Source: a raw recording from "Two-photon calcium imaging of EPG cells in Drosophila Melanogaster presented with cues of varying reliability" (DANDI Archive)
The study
The authors ask how the reliability of direction cues shapes the head-direction signal of the fly brain, and how cues are combined and learned. EPG neurons are the compass cells of the central complex. Their axons tile the protocerebral bridge, a handlebar-shaped row of glomeruli; each half maps the full circle of directions.

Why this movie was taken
It is one of many recordings under different cue conditions, not chosen for what it shows. A head-fixed adult female Drosophila (fly 38, 60D05/GCaMP7f) walks on an air-supported ball with a bright stripe and wind together, both in closed loop (moving with the fly's own turns). GCaMP7f brightens with calcium, a proxy for activity. The bridge runs across the frame. Top: fluorescence, mean of 12 planes, so depth is lost. Bottom: same view, rise above each pixel's 20th percentile in the clip; leftover brain movement also shows there. Each frame averages 3 volumes, about 0.33 s apart, 0 to 59.47 s. In-plane motion was corrected; contrast is fixed; the view may be mirrored; scale not recorded. Ball heading (cumulative degrees, sampled every 1.5 s): 0 at 0 s, -11 at 1.5 s, then -10 to -11 until 39 s; -2 at 40.5 s, -34 at 42 s, -51 at 43.5 s, 19 at 45 s, 27 at 46.5 s, 47 at 48 s, then 43 to 44 to 58.5 s.

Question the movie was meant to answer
Where along the bridge is EPG activity, and does its position or brightness change over time, including when the fly turns or stays still?

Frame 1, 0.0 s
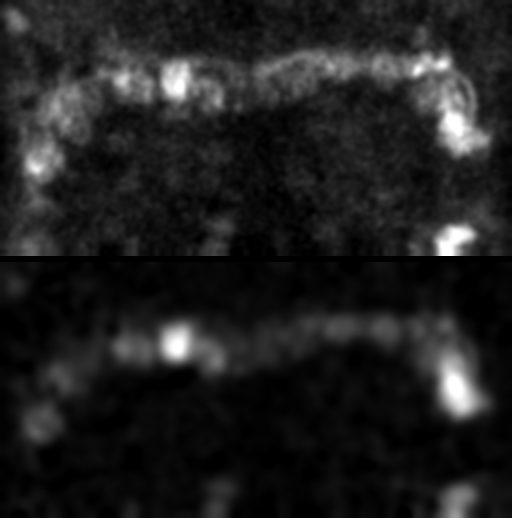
EPG neurons hold the fly's sense of direction as a local peak of activity. Other work shows that their dendrites form a ring in the ellipsoid body, where recurrent excitation and broad inhibition sustain one bump, while turning signals shift it and visual and wind inputs anchor it. Each EPG neuron sends its axon to one side of the protocerebral bridge, so the ring's single bump should appear here twice, once per half. The experiment asks how well a stripe and wind together, both tied to the fly's own turns, hold and steer that bump.

At the start the compass is already committed to one direction. GCaMP7f calcium is concentrated in a glomerulus toward the inner part of one half and in the outermost glomeruli of the other, with weaker activity in neighbouring glomeruli. Because the halves carry offset copies of the circle rather than mirror images, these unequal positions fit one heading read out twice. Both peaks stand out in the rise-above-baseline view, so they are not just densely labelled axons. The bright patch below the bridge is outside the glomerular row, possibly labelled cell bodies or neurites, and I would not count it as heading signal. A single frame cannot tell which heading the peaks represent.

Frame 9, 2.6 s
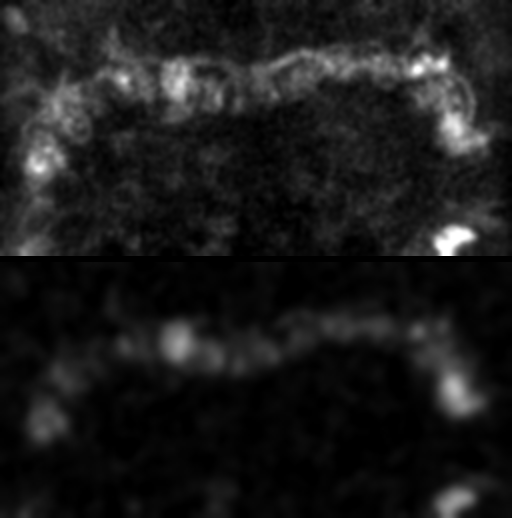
The EPG bump stays put but loses strength as the fly goes from a small turn to standing nearly still. After a brief maximum at about 0.3 s, GCaMP7f falls over the next two seconds in the same inner glomerulus of one half and the same outermost group of the other. Its weaker outward neighbour in the first half fades too instead of taking over, so this is not a bump sliding along the row. The ball turned only about 11 degrees by 1.5 s, less than the span of one glomerulus, so little shift was expected.

In other recordings, EPG activity is stronger during movement, so the decline probably reflects waning movement-related drive, with recurrent excitation and the cues holding a weaker bump in place. It outlasts the usual decay of GCaMP7f, which suggests falling activity. The patch below the bridge does not dim in parallel, arguing against bleaching, though a slight depth shift could contribute.

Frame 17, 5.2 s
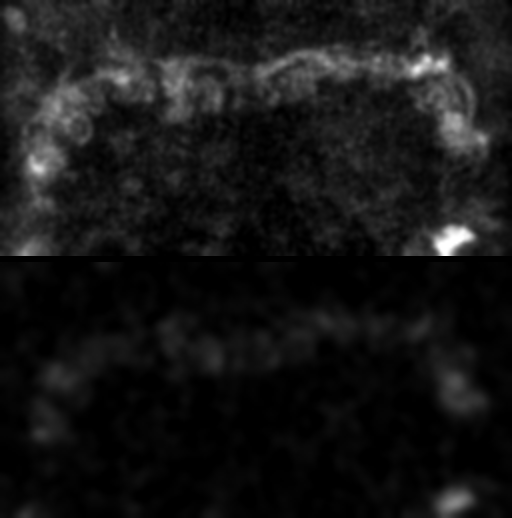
The EPG bump keeps fading while the fly stands nearly still (ball heading steady at -10 to -11 degrees), until the compass has only a faint peak. GCaMP7f in the inner glomerulus of one half falls first, nearing its neighbours' level by about 3.9 s. The outermost glomeruli of the other half decline more slowly and still hold the clearest residual at 5.2 s. The outermost glomerulus of the first half, weakly active at 2.6 s, also dims after about 4.2 s. No other glomerulus brightens in exchange, so the bump is losing strength rather than moving.

The stripe and wind remain available, so cues alone do not keep the bump strong; probably movement-related or arousal drive has waned. The uneven fading might reflect separate left- and right-projecting EPG neurons, or slight depth drift. Faint does not mean silent: if a weak bump stays here through the long pause, the percentile baseline would absorb part of it.

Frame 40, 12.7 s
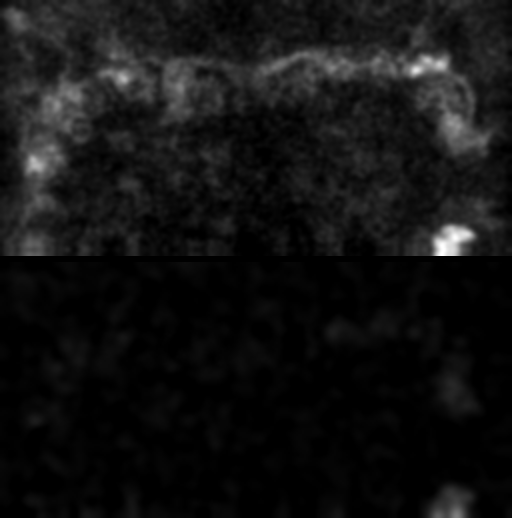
The compass settles into a low-activity state as the fly stays nearly still, with ball heading between -10 and -11 degrees. The weak GCaMP7f rise still spread over both halves of the bridge at 5.2 s is mostly gone by about 7.8 s, and then activity stays near baseline. The outermost glomeruli of the second half keep the most consistent residual, but it flickers without a trend and has no clear partner peak in the other half. I would therefore not read it as a reliable heading bump.

Stripe and wind are still present, so this weakens the idea that cues alone sustain a strong bump; low movement or arousal drive remains the likely explanation. The row's steady raw pattern probably reflects uneven labelling plus resting calcium. A persistent weak bump could be hidden in it, because these quiet seconds help set the baseline, so I cannot say whether the heading memory is lost. The late change in the patch below the bridge looks like residual movement at the image edge.

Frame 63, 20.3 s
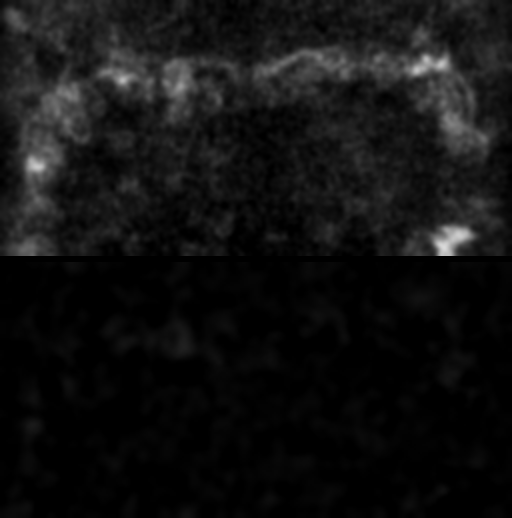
The EPG compass stays in its low-activity state, apart from a weak, brief revival of the paired bump. Around 15.4 s GCaMP7f rises together in an inner glomerulus of one half and the outermost glomeruli of the other, the same arrangement as at the start. The rise weakens over the next two seconds and is near baseline by 19.0 s; the faint inner signal at 20.3 s is no more than flicker.

Ball heading stays at -10 to -11 degrees, so turning did not drive this. Probably a short arousal or movement signal not seen in heading raised the gain of a bump held in place by recurrent excitation, or the cues re-formed it there. The paired positions favour real activity over depth drift, though its small size leaves drift possible. This tempers my last note: the outermost residual may have been part of a weak bump, and the heading was probably not lost.

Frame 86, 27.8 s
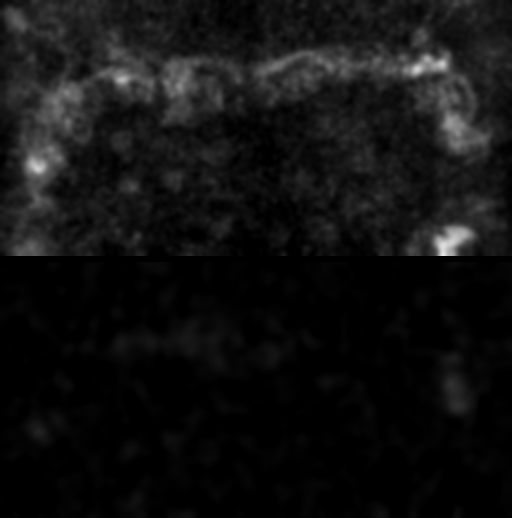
The EPG compass stays in its low state until about 25 s, then the paired bump begins to return where it was before. By 26.5 s GCaMP7f rises in the outermost glomeruli of the second half, with a faint partner in the inner part of the first half. At 27.8 s the outermost signal is stronger, while the inner one is weak and spread over neighbouring glomeruli. The faint spot near the outer end of the first half is close to flicker. It would fit one broad bump, because the two ends of each half represent neighbouring headings.

Ball heading still reads -10 to -11 degrees, so turning is not the trigger. As at 15.4 s, a small arousal or movement signal not seen in heading probably raised the gain. Return to the same place supports a direction kept by weak recurrent activity or restored by the stripe and wind; this movie cannot separate these. The steady patch below the bridge argues against a general brightening, though local depth drift remains possible.

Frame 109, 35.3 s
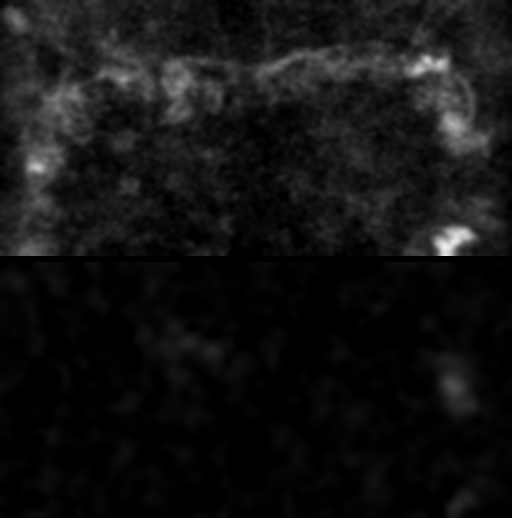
The EPG compass stays in its low state but produces two more weak, paired bumps without a recorded turn. The revival under way at 27.8 s builds briefly: around 28.4 s GCaMP7f peaks together in the outermost glomeruli of the second half and in the inner glomeruli of the first, and both copies are close to baseline by 29.4 s. At about 30.7 s the outermost glomeruli brighten again, but without a clear inner partner and together with the patch below the bridge, so I would put that down mainly to brain movement. From 33.0 s a longer episode follows, with the outermost glomeruli and an inner glomerulus of the first half raised together until about 34.6 s. By 35.3 s the partner has weakened and spread, while the outermost peak largely persists.

Ball heading remains at -10 to -11 degrees, and the bump reappears close to its earlier place. This fits gain rising and falling around a stored or cue-anchored direction, probably through arousal or small movements the heading trace misses. The patch also rises during the episode from 33 s, so brain movement may contribute to the outer signal; the inner partner favours some real activity.

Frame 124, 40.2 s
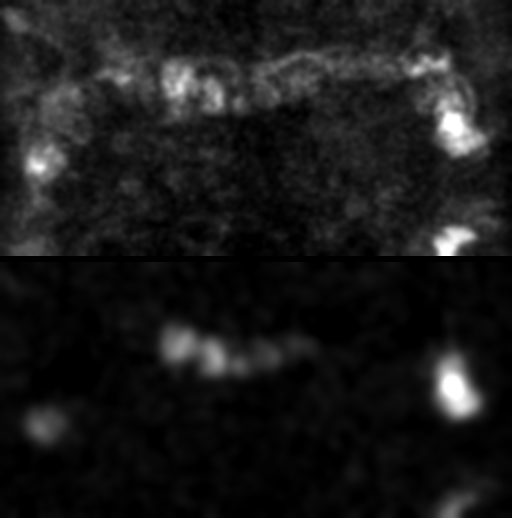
The EPG compass switches from its low state to a strong bump as the fly begins to turn. The weak episode at 35.3 s first dies away, reaching baseline by about 38 s. The outermost glomeruli of the second half brighten again from 38.9 s, an inner partner joins by 39.2 s, and over the next second summed activity along the bridge rises about fourfold. At 40.2 s GCaMP7f is strong in the outermost glomeruli of the second half and in two adjacent inner glomeruli of the first, with weaker signal continuing across the midline and in the first half's outermost glomerulus. Because each half's ends represent neighbouring headings, this fits one broad bump.

Ball heading moves from about -11 degrees at 39 s to -2 at 40.5 s, so movement-related drive probably raised the gain. The bump returns near where it was, though centred half to one glomerulus further along the row: the two inner glomeruli are now about equal, whereas at the start the outer of the pair led. This supports a retained or cue-restored direction, with some drift or a small turn in between. The patch below the bridge also brightens; it may be labelled cell bodies or neurites sharing the calcium rise, or slight brain movement, but movement cannot readily explain this widespread, paired increase.

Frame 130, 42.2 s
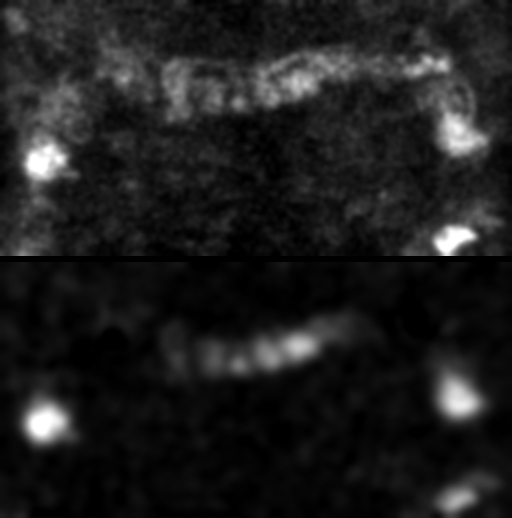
The compass holds its strong bump for about 1.6 s, then rotates it abruptly as the fly turns. Until 41.8 s GCaMP7f stays in the same paired glomeruli, though the first half's outermost glomerulus brightens modestly. By 42.2 s, one frame later, the first half's two inner glomeruli have dimmed sharply while its outermost one has more than doubled. In the second half the outermost signal weakens and the first glomeruli out from the midline strengthen. Both copies thus shift the same way along the row and wrap round their ends, as expected if each half maps the full circle.

Ball heading goes from -2 degrees at 40.5 s to -34 at 42 s, so turning signals probably pushed the bump in the ring, with the moving stripe and wind reinforcing it. The step amounts to between one and two glomeruli, roughly 40 to 100 degrees depending on how the broad profile is read, so it is at least as large as the recorded turn and probably larger. The sparse heading samples cannot establish lag or gain. The patch below the bridge is brighter than at 40.2 s but hardly changes across the step itself, so brain motion does not explain this reciprocal exchange.

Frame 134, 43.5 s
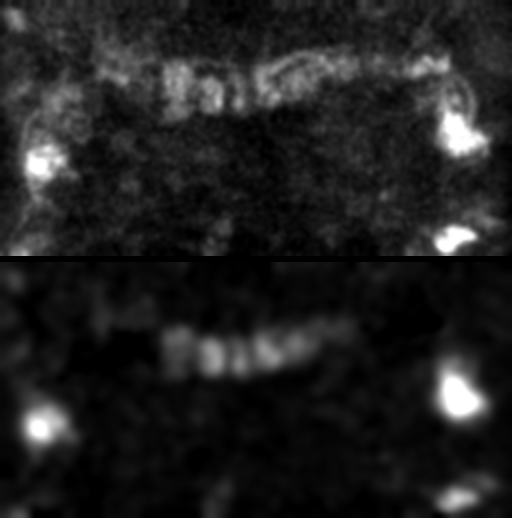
The EPG bump first advances a little further round the compass, then swings back toward its earlier position. At 42.5 s GCaMP7f strengthens in the first half's outermost glomerulus and extends outward from the midline in the second half, continuing the previous rotation. The reversal then builds gradually: the second half's outermost glomeruli recover through 42.8 s, and by 43.5 s they dominate while that half's inner glomeruli dim. Over the same second the first half's outermost glomerulus fades and its inner ones brighten. The two copies thus move back together, with broad signal still linking them across the midline.

Heading reads -34 degrees at 42 s and -51 at 43.5 s, then 19 at 45 s. The fly may have passed its extreme between samples and already been turning back; alternatively, the bump briefly departs from ball heading. Calcium lag alone would delay a reversal, not advance it. The patch below the bridge changes little, so this exchange probably reflects turning signals and cues moving a strong bump, not brain motion.

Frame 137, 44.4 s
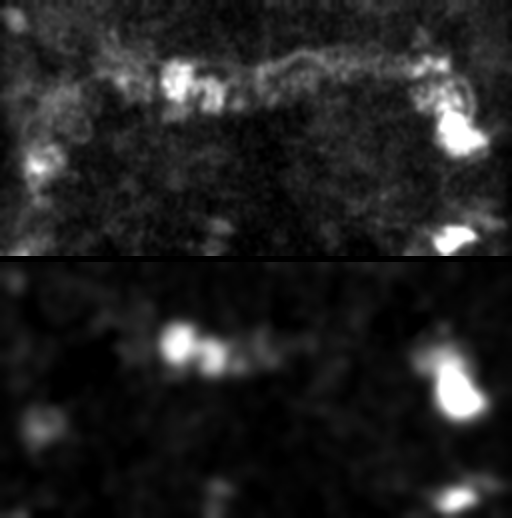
The EPG compass completes its swing back and gathers into a compact, stronger bump. Through 44.1 s GCaMP7f fades steadily in the first half's outermost glomerulus while activity builds in its inner glomeruli. By 44.4 s the peak has moved outward by about one glomerulus, leaving the one nearest the midline dim. In the second half, the glomeruli beside the midline fall to half or less of their earlier level by 44.4 s, while the glomerulus just inward of the bright outer end more than doubles. Both copies therefore shift the same way along the row.

Ball heading rises from -51 degrees at 43.5 s to 19 at 45 s, so turning signals, together with the moving cues, probably drive this rotation. The new inward signal hints that the bump is beginning to pass its pre-turn position, as a heading beyond -10 would predict. Some of the earlier breadth was probably slow GCaMP7f decay at positions just left behind. The patch below the bridge brightens over the same second, whether from brain movement or from shared calcium; a general brightening would not produce matched losses and gains along the row.

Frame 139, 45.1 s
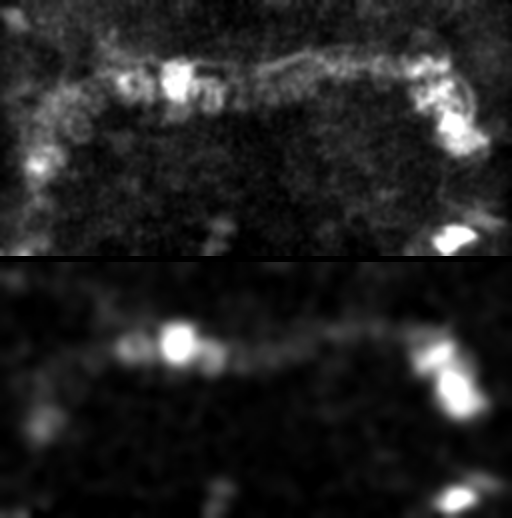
The EPG bump keeps rotating in the direction of the swing back and now passes its pre-turn position. In the first half, GCaMP7f builds in the next glomerulus outward while the inner neighbour of the peak fades by 45.1 s; the peak itself brightens but stays in place. In the second half, the glomerulus just inward of the outer end strengthens clearly as the outermost one begins to weaken, though it is still the brightest. Both copies are therefore gaining activity on the same leading side and losing it on the trailing side, which supports the earlier hint of an overshoot.

Ball heading reaches 19 degrees at 45 s, about 30 beyond its resting value. A graded handover of less than one full glomerulus fits that angle. Probably turning signals excite the leading flank of the ring while inhibition suppresses the trailing flank, with the moving cues agreeing; slow GCaMP7f decay may make the trailing activity look more persistent than it is.

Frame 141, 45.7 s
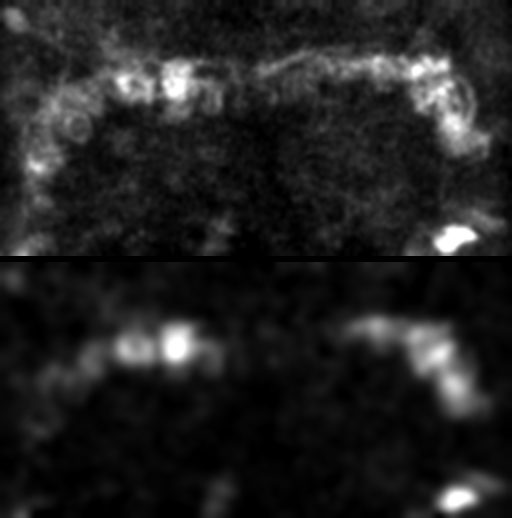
The EPG bump keeps rotating the same way, now by handing activity to its leading flank while its peak weakens and broadens. In the second half, GCaMP7f falls steadily in the outermost glomeruli, so by 45.7 s the next one inward is slightly the brighter, and activity extends into glomeruli further toward the midline. In the first half the peak stays in the same glomerulus but dims, its outward neighbour strengthens, and faint signal appears beyond that. The trailing inner neighbour fades, as does the first half's outermost glomerulus, which follows the bump by wrap-around.

Ball heading reads 19 degrees at 45 s and only 27 at 46.5 s, so the shift exceeds what that small change alone predicts. The lag of the ring or of GCaMP7f behind the earlier fast swing probably contributes, though a brief turn between samples is possible. The lower peak may reflect spread across neighbours, or less movement drive as turning slows. The patch below the bridge is steady, so brain motion is unlikely.

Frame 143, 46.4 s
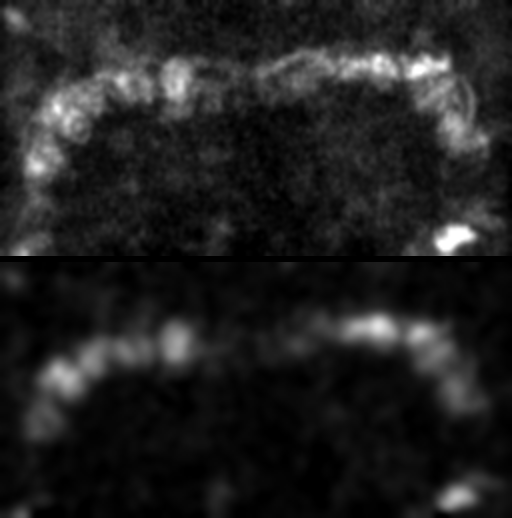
The EPG bump sweeps further the same way, spreading wide as its leading side takes over from its trailing side. In the first half, GCaMP7f falls steadily in the old inner peak and then in its outward neighbour, while activity rises in the next glomerulus and most strongly in the one beyond it. By 46.4 s that leading glomerulus, three outward from the pre-turn peak, is slightly the brightest. In the second half, the outermost glomeruli keep fading and the strongest activity moves toward the midline, also to the third glomerulus along, with faint signal just ahead. The matched shift supports rotation of the ring's bump, with slow calcium decay probably exaggerating its width.

Heading samples read only 19 degrees at 45 s and 27 at 46.5 s, too little for a shift of more than one glomerulus in this interval. This continued advance makes the lag I suggested earlier less sufficient alone. The fly may have turned further and back between samples, or the bump may be overshooting its heading. The low point between old and new peaks in the first half appears only at 46.4 s, as the patch below the bridge dims by about a third, so brief brain movement may deepen it, but not create the ordered exchange.

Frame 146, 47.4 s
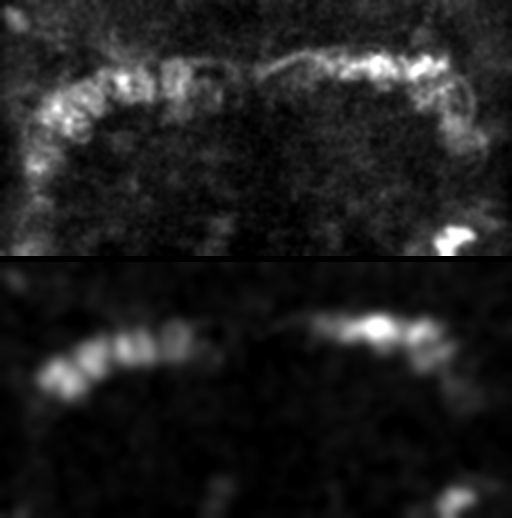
The EPG compass almost halts its sweep and narrows into one strong bump near its new position. GCaMP7f falls on both flanks. On the trailing side, the first half's old inner peak and the second half's outermost glomeruli fade markedly by 47.4 s. On the leading side, the first half's outermost glomerulus and the faint signal near the midline in the second half disappear or nearly so. Between them, the first half's two intermediate glomeruli fill the earlier gap, making a broad three-glomerulus plateau, while the second half's peak brightens in place.

Ball heading rises from 27 degrees at 46.5 s to 47 at 48 s, so most of the bump's travel came before the sampled turn ended. The centre of the bump moves less than a quarter of a glomerulus over this second and does not slide back, so loss of both edges is better read as sharpening than as correction of an overshoot. Probably broad inhibition and recurrent excitation favour one position, with stripe and wind agreeing. The patch below the bridge dips at 46.7 s and recovers, so brief brain motion may explain the momentary dimming just outward of the second half's peak, but not the matched narrowing of both copies.

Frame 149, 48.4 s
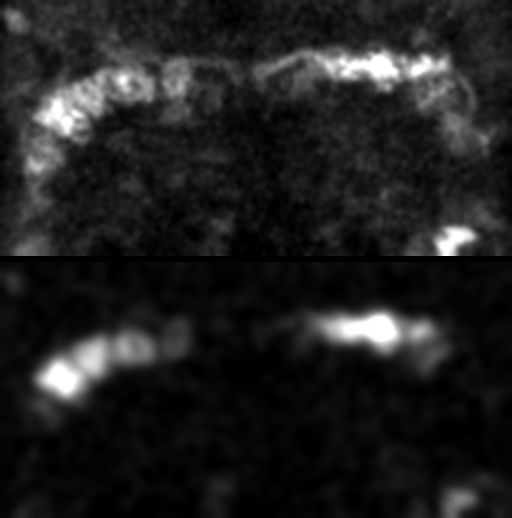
The EPG bump resumes a gradual shift in the same direction and sharpens. The first half's three-glomerulus plateau resolves into one clear peak: its outermost member brightens strongly by 48.0 s and further by 48.4 s, its middle member gains less, and the trailing inner two fade. Faint signal also returns in the outermost glomerulus. In the second half the peak strengthens and spreads toward the midline, while the outer trailing glomeruli dim.

Ball heading rises from 27 degrees at 46.5 s to 47 at 48 s, then steadies near 43 to 44, so this late advance fits the end of the turn. Recurrent excitation and broad inhibition probably concentrate activity at the new heading, with slow GCaMP7f decay stretching the trailing tail. Both peaks now lie about three glomeruli from their pre-turn places, near 140 degrees, against some 58 turned. That excess is larger than the breadth of the bumps makes uncertain, so the link between bump and ball heading has probably shifted, through overshoot, a changed anchoring to the cues, or turning that the ball record understates. The patch below the bridge dims slightly, but brain motion would not produce this paired exchange.

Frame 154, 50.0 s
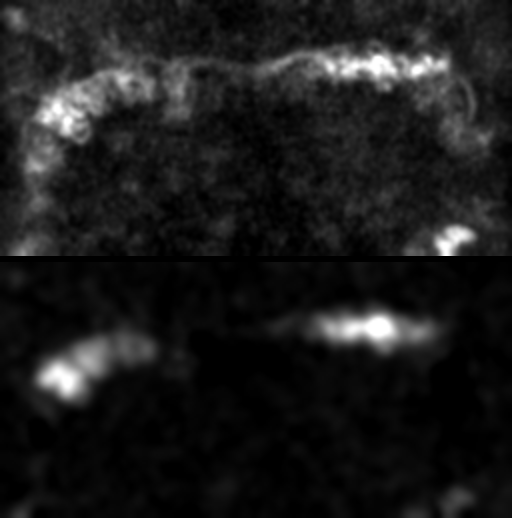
The EPG bump holds its new direction as the turn ends, first losing its trailing tail and then beginning to weaken. Within about 0.6 s, GCaMP7f drops in the first half's trailing inner glomeruli and in the outermost ones of the second half, while both peaks stay in place. The faint leading signal in the first half's outermost glomerulus also goes, and by 49.7 to 50.0 s the peaks themselves are modestly dimmer.

Ball heading settles from 47 degrees at 48 s to 43 to 44, too small a change to shift the bump visibly. The quick loss of the tail fits slow calcium decay at headings already left behind, whereas the peaks outlast such decay, so these neurons are probably still being driven by recurrent excitation and the now stationary cues. The bump does not slip back, so calcium lag alone does not explain its apparent excess rotation. The dimming resembles the start of the first pause, probably waning movement drive, though the patch below the bridge also dims, so slight brain motion may contribute.

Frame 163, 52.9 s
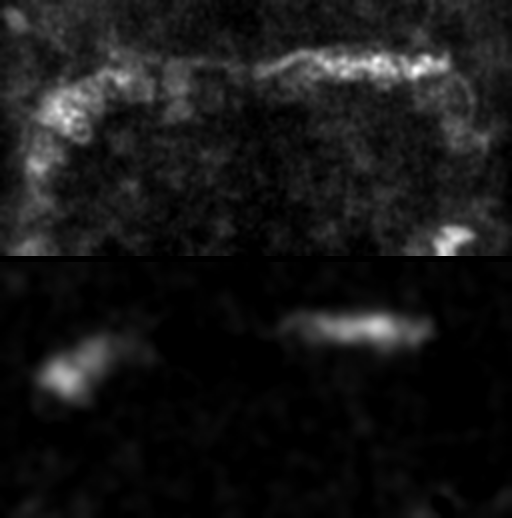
The EPG bump holds its new direction while slowly losing strength, as the fly stands nearly still at 43 to 44 degrees. GCaMP7f stays near its 50.0 s level until about 51 s, then declines unevenly, and by 52.9 s both peaks are clearly dimmer but in the same glomeruli. The peaks and their nearest neighbours in both halves all lose about a third of their signal, so the bump is scaled down with its shape largely kept. Only the first half's trailing inner glomerulus loses more, falling by more than half.

This proportional fade resembles the first pause at a different heading, supporting waning movement or arousal drive that acts as a gain, with recurrent excitation and the steady cues probably holding position. Nearly five seconds after the turn, the bump far outlasts GCaMP7f decay. These glomeruli were quiet for most of the clip, so their baseline hides little of it. The patch below the bridge keeps dimming as well, so slight brain motion could contribute, though it would hardly scale both halves alike.

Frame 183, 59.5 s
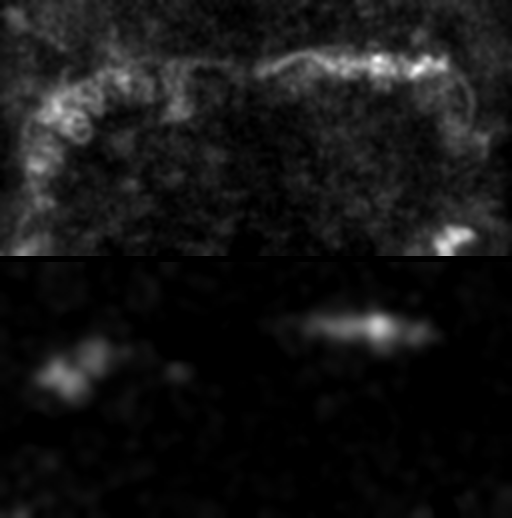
The EPG bump stays at its new heading to the end, about 11 seconds after the turn, and its strength fluctuates instead of running down. GCaMP7f falls in both halves to a low around 54.5 to 55.2 s, when the first half's peak is about a third of its 48.4 s level, recovers to nearly two thirds by 58.5 s, then drops again by 59.5 s. Both peaks stay in the same glomeruli. Ball heading holds at 43 to 44 degrees, so no shift is expected. In the second half, the flank toward the midline retracts, leaving a sharper peak.

The first bump had nearly vanished within about eight seconds of standing still, so the two pauses differ. Recurrent excitation, with stripe and wind agreeing, probably holds position while arousal or unrecorded small movements vary the gain. The contrast may be partly artificial, because the percentile baseline can hide weak activity at the old heading but little here. The paired rise and fall argues against local drift. A faint spot by the first half's inner glomeruli has no clear partner, so I would not call it a second bump.

